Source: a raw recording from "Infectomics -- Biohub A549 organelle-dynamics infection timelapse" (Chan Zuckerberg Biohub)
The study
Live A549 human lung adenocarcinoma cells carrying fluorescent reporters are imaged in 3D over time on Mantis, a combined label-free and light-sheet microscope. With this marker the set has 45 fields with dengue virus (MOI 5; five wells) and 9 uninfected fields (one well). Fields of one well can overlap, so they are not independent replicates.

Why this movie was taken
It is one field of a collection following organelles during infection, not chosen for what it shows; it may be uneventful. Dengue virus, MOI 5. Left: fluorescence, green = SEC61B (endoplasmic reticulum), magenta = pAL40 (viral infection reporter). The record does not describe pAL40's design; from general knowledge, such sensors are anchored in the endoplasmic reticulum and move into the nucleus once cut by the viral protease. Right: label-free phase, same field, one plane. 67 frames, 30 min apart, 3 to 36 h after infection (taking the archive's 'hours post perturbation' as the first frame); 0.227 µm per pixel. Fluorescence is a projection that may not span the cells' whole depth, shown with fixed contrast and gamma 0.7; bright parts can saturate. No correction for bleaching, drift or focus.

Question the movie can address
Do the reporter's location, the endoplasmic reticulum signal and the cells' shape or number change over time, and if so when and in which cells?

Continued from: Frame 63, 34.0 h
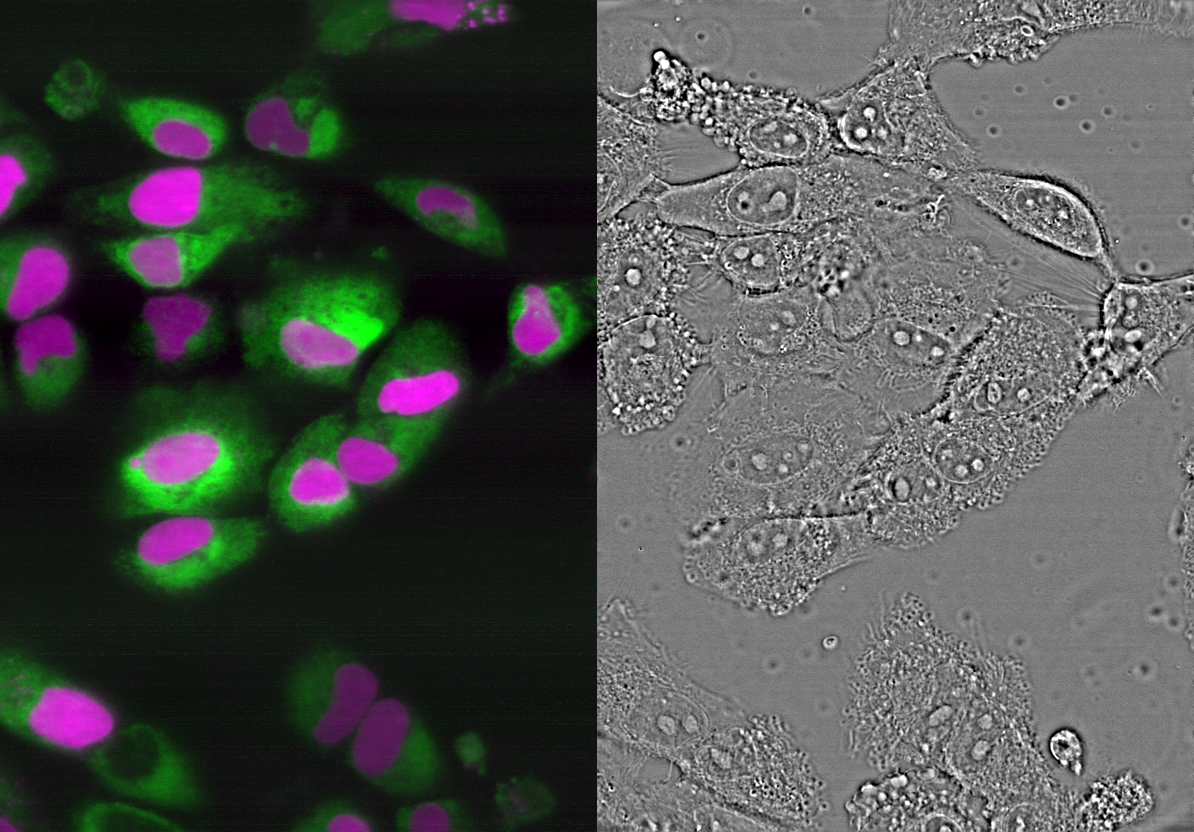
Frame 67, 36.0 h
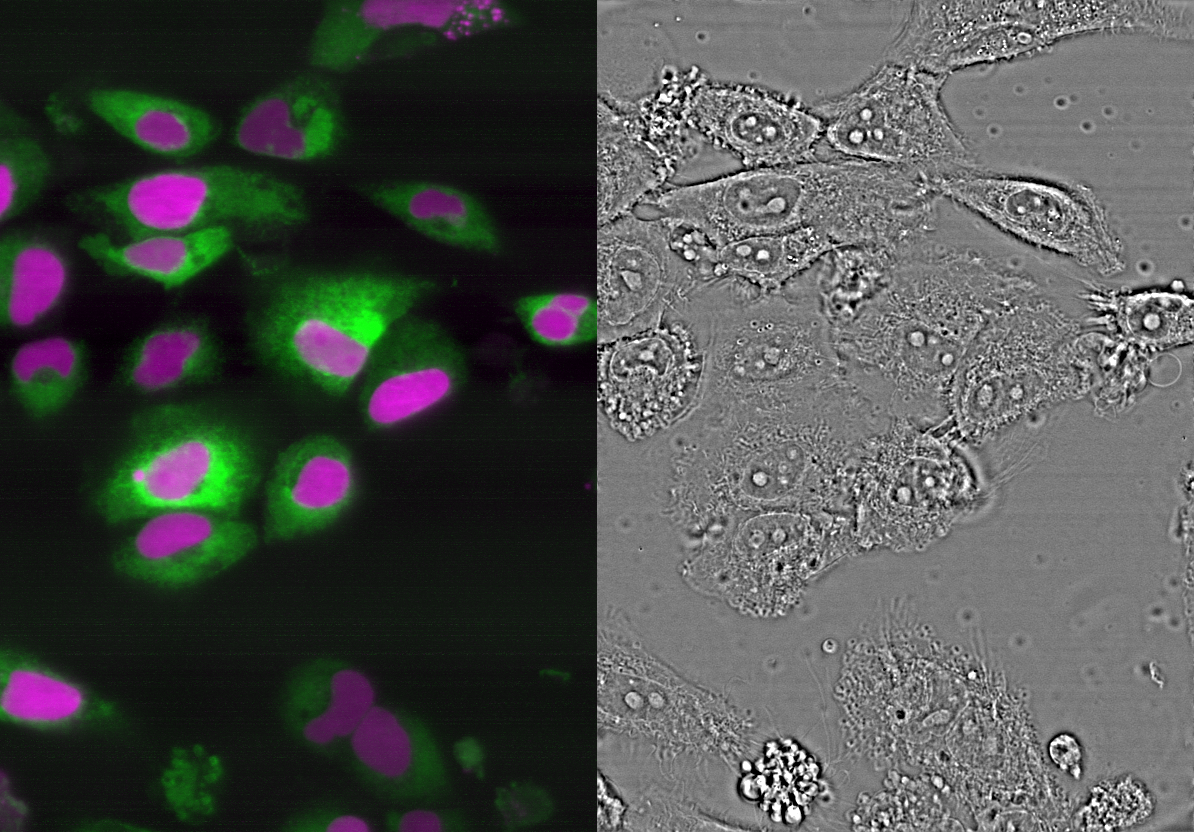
Three more cells are lost, in different ways. The SEC61B-rich, reporter-poor cell at the lower left is spread around a dark nucleus at 34 h, but by 34.5 h it has collapsed into phase-bright blebs that stay SEC61B-positive through 36 h, most consistent with apoptosis. Death therefore occurs without visible nuclear pAL40, though scant reporter leaves its infection status unknown. A pAL40-positive cell at the lower-left corner, only partly in view, collapses in the same half hour, leaving a bleb mass with faint remnants of both markers.

The middle cell of the island's lower-right trio has an intact, pAL40-loaded nucleus and continuous ER at 35.5 h; by 36 h both markers are gone at once. Earlier corpses kept membrane-bound SEC61B, so leakage alone fits poorly. Phase shows a blurred, curved edge and retraction fibres there, so abrupt contraction, lifting it out of the imaged volume, is likelier; whether this is death or mitotic rounding is undecided.

The right-flank cell withdraws, leaving the debris behind, so it did not engulf most of it. Most remaining cells keep pAL40-loaded nuclei and ordered ER, so probable protease activity is widespread well before general ER collapse.

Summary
Dengue translates its polyprotein at the ER, where the viral protease helps cut it. pAL40 probably reports this protease by moving into the nucleus once cleaved. At 3 h these A549 cells hold pAL40 in cytoplasmic haze and puncta, around mostly dark nuclei. Nuclear signal rises modestly in one cell from about 5 h, spreads through a growing subset by 10 h and occupies most nuclei by 15.5 h, while the cytoplasm pales. This timing resembles another ER-anchored sensor, which began to translocate about 8 h after dengue infection and was half-loaded at about 14 h (PMC9640912). The lower central cell lags: its nucleus stays dark through a division at 16–17 h, and its daughters load from about 19.5 h.

Reporter-positive cells keep crawling and dividing, with the last clear division at 26–27.5 h. Deaths begin at 19.5 h. By 34.5 h eight cells have been lost, one of them only partly in view; most collapse into blebs within half an hour, as in apoptosis, and one declines over hours. A ninth disappears from fluorescence at 36 h with its fate undecided. SEC61B breaks up in dying cells, while surviving cells keep a largely ordered ER, some with dense perinuclear patches.

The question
Reporter location changes clearly: nuclei are dark at 3 h, mostly loaded at 15.5 h and still loaded at 36 h, with timing that differs between cells. In two uninfected fields nuclei stay dark to 36 h, even after mitosis, and cytoplasmic reporter falls by only about a third, against about fivefold here. A field from a second infected well loads like this one. Translocation can therefore be tied to infection, though the movie does not report viral protein itself.

The ER changes little in survivors, apart from shifting patches and temporary vacuolation in one cell (22–26 h), and it fragments at death. Overall SEC61B brightness declines about as much in uninfected fields, so that decline is not an effect of virus. In other work, perinuclear ER signal rises with dengue reporter activity (PMC9640912); here the patches come and go.

Shape changes accompany migration, mitosis and death. Division adds cells early and death removes them later, but movement across the field edge prevents a reliable count. The two uninfected fields show no such blebbed corpses, keep dividing late and approach confluence, so the deaths are probably linked to infection. All uninfected fields come from one well, so this is not firm. Lobed nuclei and bleb-studded margins occur in uninfected cells too.

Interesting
1. The lower central cell divides without loading its daughters' nuclei, as uninfected cells do, whereas reporter-positive cells reload theirs promptly. Uncleaved pAL40 probably stays membrane-tethered through mitosis. Once its daughters start, they go from equal nuclear and cytoplasmic signal to about fivefold in roughly three hours, much as the upper central cell did nine hours earlier. Cells may therefore differ mainly in when infection takes hold, not in how fast it then runs. Confidence is good for the tethering, low for the shared pace. A cleavage-site mutant or a timed protease inhibitor would test both.

2. pAL40 puncta fade in most cells as nuclei fill, but they also thin in uninfected fields, though less. A cell at the top edge, in view with its nucleus from about 22 h, has both puncta and a loaded nucleus through 36 h. Puncta are more likely lysosomal or aggregated reporter that turns over independently than the main releasable pool. Confidence is low. Lysosomal labelling and photoconvertible pAL40 could separate these.

3. Nuclear reporter level does not predict death: equally loaded neighbours diverge, sisters differ, and a cell without visible nuclear signal dies, though it carries almost no reporter. Viral load, stress responses or chance could decide fate. I am confident of the mismatch here, not its cause. Caspase reporters with viral RNA or NS3 staining, in infected and uninfected wells, would test this.

